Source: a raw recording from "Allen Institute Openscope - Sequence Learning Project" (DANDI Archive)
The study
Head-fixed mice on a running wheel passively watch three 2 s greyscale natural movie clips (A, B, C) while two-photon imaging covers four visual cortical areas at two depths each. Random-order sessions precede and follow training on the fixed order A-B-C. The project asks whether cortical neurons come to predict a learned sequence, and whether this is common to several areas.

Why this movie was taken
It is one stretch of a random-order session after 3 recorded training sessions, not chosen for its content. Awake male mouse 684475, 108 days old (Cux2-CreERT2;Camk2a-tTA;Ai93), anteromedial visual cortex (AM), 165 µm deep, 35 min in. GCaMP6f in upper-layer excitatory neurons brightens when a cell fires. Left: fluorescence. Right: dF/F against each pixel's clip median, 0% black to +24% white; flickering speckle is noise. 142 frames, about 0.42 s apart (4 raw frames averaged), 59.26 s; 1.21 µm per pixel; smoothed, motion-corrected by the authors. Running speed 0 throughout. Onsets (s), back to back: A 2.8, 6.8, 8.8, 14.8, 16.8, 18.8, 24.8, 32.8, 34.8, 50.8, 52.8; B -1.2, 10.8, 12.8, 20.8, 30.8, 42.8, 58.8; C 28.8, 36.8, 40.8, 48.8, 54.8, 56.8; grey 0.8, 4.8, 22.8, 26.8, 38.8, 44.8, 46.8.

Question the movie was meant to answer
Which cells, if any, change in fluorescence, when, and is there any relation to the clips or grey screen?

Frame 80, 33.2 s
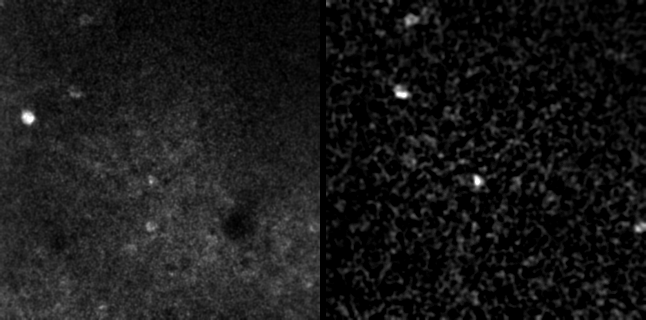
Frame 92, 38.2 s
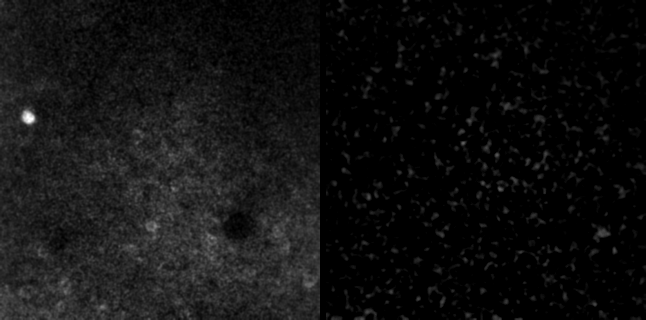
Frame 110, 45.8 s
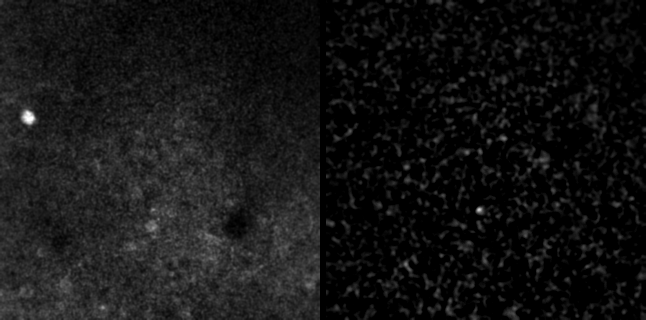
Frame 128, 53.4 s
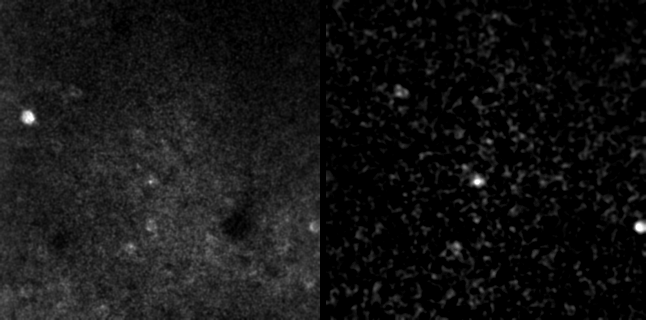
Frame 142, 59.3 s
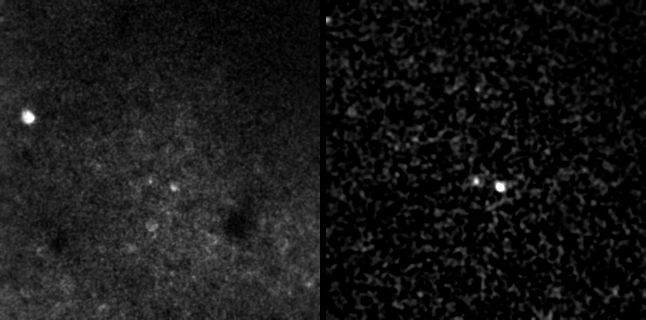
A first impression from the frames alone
Late-C cell fires at the end of five of six C clips, and its only failure is the only C followed by the trained successor A. Seen: events at 30.7, 38.7, 42.0, 56.3 and 58.8 s end C clips followed by B, grey, B, C and B. The silent case is the C at 48.8 s, followed by A at 50.8 s. Several signals peak near or just after the switch, so part of the response could in principle reflect violation of the trained C-to-A order. Against this, firing starts 0.5-0.8 s before the switch at 42.0 and 56.3 s, so late-scene tuning is the simpler reading, and one failure in six could fall anywhere. The notes also report firing around C-to-A in a training session. The failing C was also the only one after 4 s of grey.

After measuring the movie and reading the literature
Cell marks late scene, whatever follows
One visual-cortex cell of an awake mouse brightened near the end of 14 of 15 showings of one movie clip (one of the 14 only weakly), and the usual next clip does not by itself silence it, because it responded in 2 of the 3 showings that this clip followed.

First, what the claim lacks. The decisive comparison, all C trials of the random sessions before and after training, could not be run: I had two one-minute excerpts with 15 C trials, 3 of them followed by A, and no pre-training movie, gaze or pupil.

Seen. One AM cell responds near the end of C in 5 of 6 clips of the main movie (52-74% dF/F, noise 2.5%) and shows nothing above 3 SD elsewhere. The sixth C, at 48.8 s, gives no response. Movement is 0.3 px or less; a field dip of at most 2% is too small to matter; A-tuned neighbours fire half a second later. The first reader's events and the miss are confirmed.

The miss was the only C followed by the trained successor A. In the next day's movie the same cell (local image match r = 0.95) is followed by A twice and responds normally twice, 59.8% and 53.3%. Together: 2 of 3 C-to-A and 11 of 12 other trials exceed 20% (p = 0.37). The weakest response precedes B. An all-or-none rule is therefore contradicted. A modest effect is not: the C-to-A mean, miss included, is 37% against 52% (p = 0.32), and at a low threshold the sole miss in 15 is C-to-A.

Timing supports late-scene tuning only in part. In 3 of 14 responses a frame exceeds 3 SD at or before the switch, with successors B, C and A; in the other 11 the first such frame straddles or follows it. Indicator lag and bins of 0.42 s would do this (inference), but a response to the end of C remains a rival at about 9%. Why one trial failed is untested; it was also the only C of 15 after two greys, while 4 of 4 after one grey were strong.

Could processing have produced it? Four-frame averaging blurs the timing and so limits the late-scene against offset question. Smoothing and the clip-median baseline cannot create events of 50-70% in a single cell locked to C, and I measured from the left fluorescence panel, not the dF/F panel. Excerpting is the main risk: one minute with one C-to-A trial made the pattern look like a rule.

The spot 70 um away correlates with the cell but is silent in two strong events of the next day; dendrite or separate neuron is open. Weak late-C signals in training (5 of 10) say nothing on prediction. In other mice, 1 of 3 movies has a late-C site beyond shuffle, an untrained V1 mouse.

Nearest known: movie-fields in AM-PM (PMC10619982) and time-precise, gain-variable episodes in V1 (PMC8397750). Nothing new is left beyond another example. The claim covers one cell.

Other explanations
(1) Successor effect of the trained order (response suppressed when A follows, or enhanced by violation): about 3%. For: the one miss precedes A; lower C-to-A mean. Against: 2 of 3 C-to-A trials respond at normal size; near-failure on C-to-B; on the missed trial the pre-switch part is absent too, although only 3 of 14 responses show one.
(2) Response to the end of C or to any switch after C: about 9%. For: in 11 of 14 responses no frame wholly before the switch exceeds 3 SD. Against: 3 do; on the 40.8 s trial the signal is already 15.0% and then 42.2% by 0.07 s after the switch. Finer time bins were not available.
(3) Double grey before C abolishes the response, on top of late-scene tuning: open, about 5% for the miss. For: the missed C is the only 1 of 15 after two greys. Single grey leaves responses intact in 4 of 4 (69.9, 72.1, 56.7, 59.8%).
(4) Motion, focus, display: below 1%.
(5) Spot is a separate neuron or bouton, not a dendrite: about 40%, open. For: silent in 2 strong cell events of rec_16014998 (18.8, 56.8 s). Against: r = 0.62-0.74 and a faint linking process in a smoothed correlation map.

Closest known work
Nearest: PMC10619982 (opened at passages): 97% of LGN, V1 and AM-PM neurons of head-fixed mice have movie-fields, short segments of raised firing. Same: a passive AM cell locked to a moment of a movie. Differs: spikes, continuous movie, no A-B-C training. Left as new: nothing beyond one more cell.
PMC8397750 (opened at passages): V1 L2/3 calcium episodes precise in movie time, variable in gain across trials and weeks. Same: fixed time, variable gain. Differs: V1, GCaMP6s, no reordering of clips.
PMC10849505 (opened at passages): after sequence training, V1 L2/3 shows no significant substitution error but does show an omission signal. Consistent with the lack of a clear successor effect here; gratings, populations.
PMC9981605 (abstract in a check only): unexpected gratings enhance encoding in V1; the analogue of the reading not supported here.

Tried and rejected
All-or-none successor rule: contradicted. Motion and repeated frames at the miss: none; a field dip of up to 2% exists but is too small. General unresponsiveness at the miss: A cells fire right after. Is the miss shared by other late-C cells: not testable, only the cell and its spot pass the screen in the main movie. My earlier count of late-C cells in 2 of 3 other mice: withdrawn after label shuffling, now 1 of 3. Training movie: cannot compare successors (all C-to-A), and its low amplitudes cannot be read as prediction because the labelled depth is 175 not 165 um and the cell looks different. Could not be run: a pre-training movie of this mouse, the full session, gaze or pupil, finer time bins.

